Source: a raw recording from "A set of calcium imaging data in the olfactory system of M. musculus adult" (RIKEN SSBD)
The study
In vivo two-photon GCaMP imaging at several levels of the olfactory system, comparing activity during nasal airflow with activity during odors at several dilutions.

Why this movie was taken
It is one trial of a series with odor and airflow stimuli; this one is labelled amyl acetate 1:2000 (inferred from 'aa2000'). Nobody chose it for what it shows. The field is olfactory bulb glomeruli, with signal inferred to be from mitral/tufted cell dendrites; the GCaMP variant is not recorded. Artificial sniffing, one cycle per 0.6 s, is inferred. Both panels show the same 505 x 24 µm strip (0.66 µm per pixel, enlarged 3x). Top, gray: lightly smoothed fluorescence, fixed contrast. Bottom: dF/F against the mean of 36-41 s, 4 µm blur; black no change, red +30%, yellow +80%, white +150% or more, blue -25%, cyan -50%. There are 253 frames, 0.111 s apart, each the mean of 3 scans, covering 36.0-63.9 s of a 70 s recording. Stimulus times are not recorded; onset near 43 s is inferred from sampled trials of the series, and the end is unknown. No motion or bleaching correction; detector offset not subtracted.

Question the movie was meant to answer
Does fluorescence along the strip change around odor delivery, and if so where, when and in which direction?

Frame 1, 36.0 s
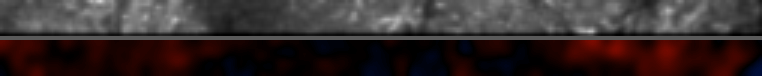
The strip crosses several olfactory bulb glomeruli, the neuropil balls where axons of sensory neurons sharing one odorant receptor excite the apical dendritic tufts of mitral and tufted cells. The GCaMP signal probably comes from those tufts, where it reports calcium entering with synaptic drive and with spikes that travel back into the dendrites. Periglomerular and short-axon cells shape this drive through inhibition, so an odor can raise or lower calcium in a given glomerulus. Other work shows that many olfactory sensory neurons also respond to mechanical stimuli such as airflow (reviewed in PMC12506969), so clean air drawn through the nose can itself drive sniff-locked activity. The trial asks what amyl acetate, probably at 1:2000, adds to or subtracts from that background.

At 36.0 s, before the inferred odor onset, the tufts have resting fluorescence in textured patches separated by dimmer gaps, probably glomerular neuropil and the borders or vessels between. Calcium is not uniform: stretches toward both ends of the strip sit about 4–7% above their own 36–41 s mean, reaching about 15% in the brightest spots, while the middle stays near it. Because this frame belongs to the baseline window, the excess reflects ongoing fluctuation, perhaps one phase of an airflow-driven cycle, though slow drift or tissue motion could contribute. One frame cannot separate these.

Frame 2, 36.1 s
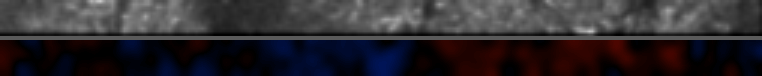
The tufts are still in their pre-odor state, and their calcium signal fluctuates differently from one stretch to the next. Over 0.11 s the modest excess toward the far end, about 6%, and the one at the near end largely fade, the middle slips about 4% below its baseline mean, and much of the other half stays slightly above it. Slow drift, which I raised earlier, cannot by itself explain so quick a change.

Glomeruli at different phases of an airflow-driven cycle could produce this pattern, since 0.11 s is about a fifth of the inferred 0.6 s sniff. Whole stretches of dendrite change together, which photon noise would not do, and changes of a few percent are within what a fast GCaMP could follow. A slight movement in depth remains possible; the dendritic texture stays in place, which argues against a large sideways shift. Two frames show no rhythm yet, so this is baseline variability against which any odor response must be judged.

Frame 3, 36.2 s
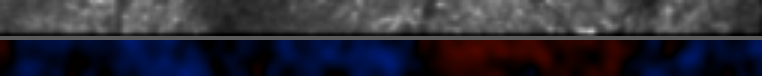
The tufts remain in their pre-odor state, but their calcium fluctuations now fall into regional blocks. Much of the first half of the strip and the far end sit below their own baseline means, by about 3–7% on average, while one stretch just past the middle, roughly 120–130 µm long, stays about 3–5% above. That stretch has kept its excess since the previous frame, and its inner edge lies close to a dim gap in the neuropil. This suits one large glomerulus or two neighbours whose dendrites share sensory input, in a different phase of an airflow-driven cycle from the tissue around them.

Such coordinated changes over tens of micrometres point to shared input. A small movement in depth could also link them, although the texture and the dim gaps hold their places. Three frames span about a third of the inferred sniff, so rhythm remains untested.

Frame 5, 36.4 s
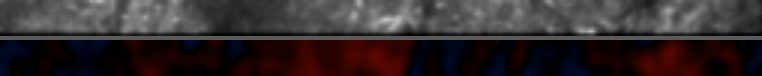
The glomerular tufts have largely swapped states within about 0.22 s, still before the inferred odor onset. Dendrites in the middle of the strip climb from below to modestly above their baseline mean, while the stretch past the dim gap, high in the last two notes, falls to near or slightly below its own. The middle rises first; parts of the first half and the far end follow about 0.1 s later, so the tufts do not rise together.

The switch in sign now falls sharply at that dim gap, strengthening the idea that it separates glomeruli with different input. Staggered sensory drive from airflow, shaped by local inhibition, is a probable cause: this interval is just over a third of the inferred sniff. Tissue movement in depth remains possible, but opposite changes beside a stable gap make a uniform shift less likely. No cycle has yet repeated, so a sniff rhythm is unproven.

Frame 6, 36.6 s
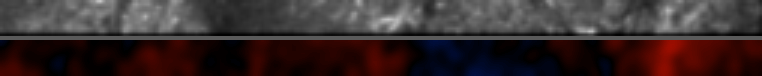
The tufts at the two ends of the strip are now gaining calcium while those in the middle begin to lose it, still before the inferred odor onset. Over about 0.1 s the far end strengthens most, to about 10% above its baseline mean and 16–20% in its brightest part, and the near end turns from mixed to modestly positive. The middle, which rose first, weakens by about two percentage points in most of its length, and dendrites just past the dim gap stay slightly below their mean.

This order, middle then ends, supports staggered drive to separate glomeruli, perhaps because airflow excites their sensory neurons at different phases, with local inhibition adding to the spread. Both ends were also raised at 36.0 s, almost one inferred sniff ago, so this could be the first sign of a repeating cycle. One near-return is weak evidence, though, and small movements in depth could still contribute. The sign change remains at the gap, as expected if it divides functional units.

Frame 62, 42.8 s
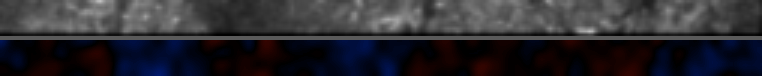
The glomerular tufts have kept cycling through the six seconds since the last note, with a regular period of 0.60 s that accounts for most of the fluctuation in every stretch. The swing is small, about ±5% in the middle, the second near-end domain and the far end, and ±2–3% elsewhere. Each stretch keeps its own phase: the middle peaks first, the second near-end domain and the far end about 0.1 s later, the near-end domain about 0.15 s later, and the tufts past the dim gap run nearly opposite. In the last cycle the far end recovered only to its mean, and by 42.8 s the middle is again just below its own.

A rhythm matching the inferred artificial sniff, with a stable phase in each glomerulus, strongly suggests airflow-driven sensory input, probably shaped by local inhibition. Rhythmic tissue movement is a weaker explanation, because neighbours differ in phase and the texture barely shifts.

The far end also sinks slowly, from about 3% above its mean early in the baseline to about 4% below it, before any evident odor. Its excitability or focus is probably drifting slightly.

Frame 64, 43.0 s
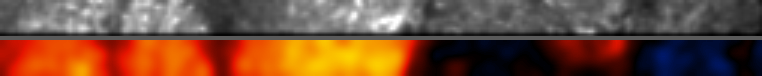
The odor response has probably begun: dendritic tufts on the near side of the dim gap take in a large calcium load within about 0.2 s, far beyond any baseline cycle so far. The middle leads, reaching just over 20% above its mean by 42.9 s and about 60–70% by 43.0 s; both near-end domains lag, at about 10%, then reach 40–50%. This repeats the middle-first order of the airflow rhythm, as expected if amyl acetate arrives with one inhalation and strongly excites sensory neurons feeding these glomeruli. The dendritic texture brightens in place, making tissue movement a poor explanation.

The response stops abruptly at the dim gap, strong support for a glomerular border. Two weaker bands split the first half into domains roughly 60 µm wide, probably separate glomeruli. Past the gap, most tufts stay near baseline, but one patch about 50 µm wide starts rising late, to about 11%, so that stretch probably holds more than one unit. The far end was already below its mean, so odor-evoked inhibition is not shown.

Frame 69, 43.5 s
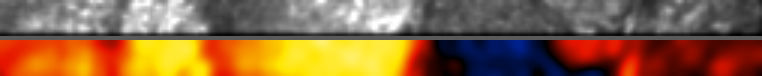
The odor response is now riding on the sniff rhythm: mitral and tufted dendrites in the middle peak about 85% above baseline at 43.1–43.2 s, sag to about 70%, then take in calcium again to more than 90% by 43.5 s. This second rise starts about 0.6 s after the first, matching the inferred sniff, so each inhalation probably delivers a new burst of sensory input before calcium or its sensor has recovered. In a trial of the same field labelled as increased airflow, the middle and the near-end domain rise by less than 20%, so airflow alone is a poor explanation for so large a load in these two.

The glomerular domains differ in timing. The nearest to the near end peaks near 70% at about 43.2 s and is still falling, while its neighbour rises again with the middle. The patch past the gap peaks near 30–35% at 43.2 s, then drops to below 20%, and the far end climbs only late, to about 15%. The patch responds at least as strongly in the airflow trial, so its rise need not be due to odor.

Dendrites just past the gap sink to about 7% below baseline and stay there even as the middle sags, unlike their earlier opposite-phase cycling. The drop is only slightly deeper than their lowest baseline trough, but it fills the part of the cycle when they would normally rise. Lateral inhibition could hold them down.

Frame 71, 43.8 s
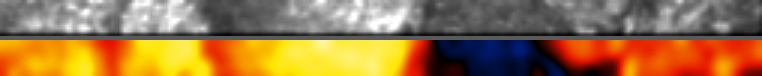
The second inhalation's drive is now spreading through the glomeruli in the same order as the first. Dendrites in the middle peak near 100% above baseline at about 43.6 s and then begin to sag, while the domain nearest the near end keeps rising to about 65%. The far end goes from roughly 15% to about 40% and is still climbing. A repeated lag points to a stable difference in input between glomeruli, probably how soon their sensory neurons reach threshold as odor builds up. The far end's stronger second rise suggests weaker input that needs more odor or adds up over sniffs, with residual calcium helping.

Dendrites in a stretch about 50 µm wide past the gap stay about 6–7% below baseline through the part of the sniff in which they previously swung back up. This makes stimulus-evoked suppression more likely, and because neighbours on both sides brighten, a shared movement in depth is a poor explanation. Lateral inhibition is a probable cause, though loss of airflow-driven input could look the same.

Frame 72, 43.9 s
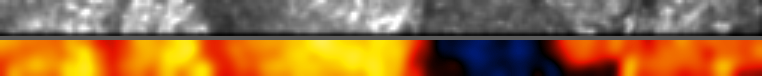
The responding glomeruli are entering the lull after the second inhalation's drive. Over 0.11 s, mitral and tufted dendrites in the middle drop by about 20 percentage points, to roughly 70–80% above baseline, and the second near-end domain falls by about 14. The domain nearest the near end, which was rising in the last note, only eases back by about 4. The far end creeps up to about 45% instead of falling with them, consistent with its later timing. Sensory input has probably waned between inhalations, while calcium clearance and slow GCaMP unbinding keep the signal well above baseline. The graded fall, steepest in the middle, fits the sequence in which the glomeruli were driven.

The stretch past the dim gap stays about 6% below baseline and deepens no further. It neither rebounds as its neighbours weaken nor follows them down, which fits suppression outlasting one burst, though lateral inhibition and lost airflow drive remain indistinguishable.

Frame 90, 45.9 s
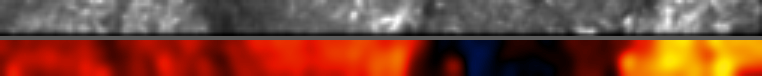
The glomeruli have diverged over these two seconds: the early responders are losing drive while the far-end unit built a sustained response that is only now beginning to ease. Mitral and tufted dendrites in the middle cycle between about 34% and 63% above baseline, against peaks near 100% earlier, and both near-end domains have fallen further. Because both peaks and troughs are lower, this is not just sniff phase. Sensory adaptation or presynaptic inhibition of sensory axon terminals is a probable cause; in other work on repeated odor pulses, bulb output declined while sensory input stayed relatively stable (PMC8474650).

The far end climbed from about 45% to a peak near 75% at about 45 s, over 80% in its brightest part, and stands at about 64% now. It dips only slightly within each sniff, which supports summation across inhalations, and its rise while the middle fell makes a general fall in odor a poor explanation for that fall. The same unit keeps a clear 0.6 s swing in the airflow trial, so slow calcium handling alone does not explain the smooth response. Its neighbour, the small patch past the gap, has dropped to about 7–14% but still peaks about 0.2 s after the middle, so a glomerular border probably separates them.

The stretch just past the gap averages 4–5% below baseline over each sniff. It reaches a similar depth in the airflow trial, though about a second later, so more airflow alone can suppress it and the odor is not needed.

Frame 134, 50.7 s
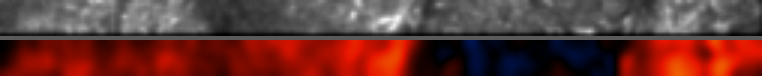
The glomeruli have weakened overall, yet sniff-locked drive persists. Mitral and tufted dendrites in the middle now swing from about 12% to 37% above baseline within one cycle; peak and trough have both fallen since 45.9 s, while the swing is only slightly smaller. Each inhalation therefore still delivers input, and the loss is mostly in the sustained calcium beneath it.

The timing between glomeruli has changed. The near-end domain still peaks about 0.1 s after the middle, but its neighbour, which lagged the middle by about 0.1 s before odor, now peaks within about 0.02 s of it: the neighbour has advanced in the sniff cycle while the middle has slipped slightly later. In the airflow trial that neighbour keeps its phase. Phase shifts with odor but not with airflow rate have been reported for mitral and tufted cells (cited in PMC12506969), so odor-driven input has probably replaced part of the airflow-driven timing here.

The far-end unit has dropped to about 25–35%, still with little dip. Slower adaptation could explain its later decline, but with every responder lower, waning odor is now also plausible.

The patch past the gap has lost its response and joined its neighbour at or slightly below baseline, across about 120 µm. Persistent inhibition driven by airflow or odor could explain this. The deficit of that neighbour began abruptly at stimulus onset, which makes bleaching or slow focus drift a poor explanation.

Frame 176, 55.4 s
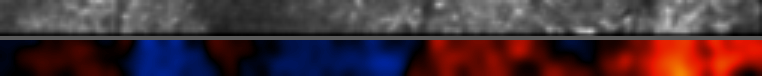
The early responders have lost their sustained odor-evoked calcium. After holding near 25–30% above baseline on sniff average for several seconds, mitral and tufted dendrites in the middle make a last strong peak at 54.5 s. They then fall from about 20% above to 7% below baseline over one inferred sniff, without the next rise. The near-end domain makes a last smaller peak of about 20% at 55.0 s, then sinks toward baseline, while its neighbour falls to about 10% below. Odor or the extra airflow drive has probably stopped, with lingering inhibition possibly adding to the undershoot.

The long-suppressed stretch past the gap does the reverse, climbing from near baseline to about 12–15% above as the middle falls. This peak comes at the phase expected from its earlier cycles, so a lengthened sniff is a poor explanation for the missing rise. It is also more than twice the highest baseline peak, so release from inhibition probably adds to the airflow rhythm. Recovery makes bleaching or steady focus drift a poorer explanation for its earlier deficit.

The far end rises from about 17–20% to above 30%, and about 40% in its brightest part, just as the others fall. Released inhibition could also cause this, as could odor that lingers for its more slowly responding sensory neurons.

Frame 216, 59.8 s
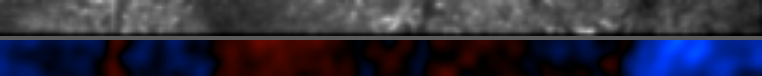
The glomeruli have left the odor-evoked state, and they did so in sequence, with the far-end unit reversing last and most strongly. Its mitral and tufted dendrites held near 30% above baseline until about 56.3 s, roughly a second after the middle had dropped below its own mean. They then fell through baseline at 57.5 s and have settled about 18% below it, so this is a change of state, not a cycle trough. The deficit stops sharply at its border with a neighbour near baseline, arguing against uniform bleaching. Post-odor inhibition, or adapted sensory neurons no longer carrying airflow drive, could cause it; local focus drift remains possible.

The second near-end domain and the middle also undershot, by about 15% and 10%, for about three seconds and are now recovering, with the middle reaching about 5% above baseline by 59.8 s. A small 0.6 s rhythm persisted in both and past the gap, so airflow probably continued.

Past the gap, the excess peaked at about 15–20% near 56.0 s and then settled to about 3–7% on sniff average, so a strong brief rebound gave way to a weaker lasting one. In the airflow trial of the same field the far end and the second near-end domain also undershoot, by about 10%, and this stretch overshoots by 6–8%. Such after-effects are therefore not unique to the odor. Inverted activity after odor offset is known in bulb glomeruli (PMC13066794).

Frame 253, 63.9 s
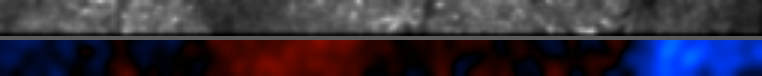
The responding glomeruli have returned to a weak rhythm resembling the pre-odor one, while the far-end unit stays shut down. Mitral and tufted dendrites in the middle peak about 13–18% above baseline, the adjoining near-end domain follows about 0.1 s later, and the domain nearest the near end only recovers to near baseline another 0.1 s on. The middle then sags, dips below baseline beside the gap, and is rising again by 63.9 s, about one inferred sniff after its last rise. Airflow-driven sensory input therefore probably continues. The adjoining domain, which had pulsed almost together with the middle during odor, has returned to its pre-odor lag, so its phase shift was reversible.

Past the gap, dendrites again run partly opposite to the middle, with a swing of about ±3% on a mean still about 3–4% above baseline. The cycle alone is too small to account for the much larger excess at 55.4 s, which favours release from inhibition for most of it.

The far end holds about 20–23% below baseline, and near 28% in its brightest part, over six seconds after it crossed its mean. Its cycle is about a fifth of its pre-odor size. Lasting inhibition or adapted sensory neurons could silence its airflow drive, though local focus drift remains possible.

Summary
Sensory neuron axons excite mitral and tufted dendrites within each glomerulus, local interneurons inhibit them, and GCaMP reports the resulting calcium. Before odor (36.0–42.8 s), the dendrites cycled by about ±2–5% every 0.60 s in a staggered order suggesting airflow-driven input. At 42.9–43.0 s, glomeruli from the near end through the middle took up calcium, peaking near 100% above baseline in the middle and pulsing about every 0.6 s. Dendrites just past a dim gap fell about 4–7% below baseline instead. The early responders then declined, probably through sensory adaptation or presynaptic inhibition, while the far-end unit built to about 75% at 45 s before easing. The middle kept pulsing around 25–30% until 54.6 s, then dropped below baseline by 55.2 s, so the drive probably ended near 55 s. The stretch past the gap rebounded at once, peaking at 15–20% near 56 s. The far end rose briefly, fell through baseline only at 57.5 s, and was 20–23% below it by 63.9 s, while a weak rhythm returned in the middle.

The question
Yes: calcium signal changes around the inferred odor delivery, differently in each glomerular domain. The near-end and middle domains rise from about 42.9 s, peak by 43.2–43.6 s, and lose their elevation near 55 s. The far end rises from about 43.5 s, peaks near 45 s, and reverses after 57 s. The stretch past the gap stays about 3–5% below baseline on sniff average from 43.3 to about 54.5 s. This is small but well beyond its baseline sniff averages, which stay within about 2%.

A trial of the same field labelled as increased airflow helps separate causes. There the middle and near-end domain rise by less than 20%, against 99% and 69% here, so most of their response probably needs the odor. The patch past the gap (43%, against 32%), the second near-end domain (48%, against 88%) and the far end (53%, against 76%) are strongly excited in that trial too. The suppression past the gap and its later rebound also appear there at similar size. These changes therefore cannot be credited to amyl acetate alone. Stimulus times are unrecorded, airflow during this trial is unknown, and each condition is represented by one trial.

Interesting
1. The far-end unit reverses from strong excitation to a lasting deficit (45.9, 59.8, 63.9 s) and outlasts the other responders by about two seconds. Its deficit is about twice that in the airflow trial. Post-odor inhibition or adapted sensory neurons could silence its airflow drive; inverted activity after odor offset is known in bulb glomeruli (PMC13066794). I am confident of the reversal but not the cause, since local focus drift remains possible. Repeat trials with a calcium-independent reference label and separate imaging of sensory axon terminals would test this.

2. Sniff-locked swings in the middle persist while sustained calcium falls (45.9–54 s): the swing stays near ±12% as the mean falls from about 50% to below 30%. Phasic input may adapt less than the tonic component, preserving sniff timing. I am moderately confident, because sensor kinetics shape both components. Varying sniff rate and comparing axon terminals with mitral/tufted dendrites would test it.

3. The second near-end domain changes its phase during odor. It lags the middle by about 0.10 s before odor, about 0.02 s during it, and about 0.14 s afterward, while the near-end domain keeps a lag of 0.10–0.19 s. In the airflow trial the second domain's own phase does not move. Odor may thus shift sniff timing in ways airflow does not, as reported for mitral and tufted cells (cited in PMC12506969). I am fairly confident of the shift, which averages many cycles, but it is smaller than one frame and larger odor-evoked calcium could alter sensor timing. Faster imaging with recorded airflow, several odor dilutions and local blockade of inhibition would test it.

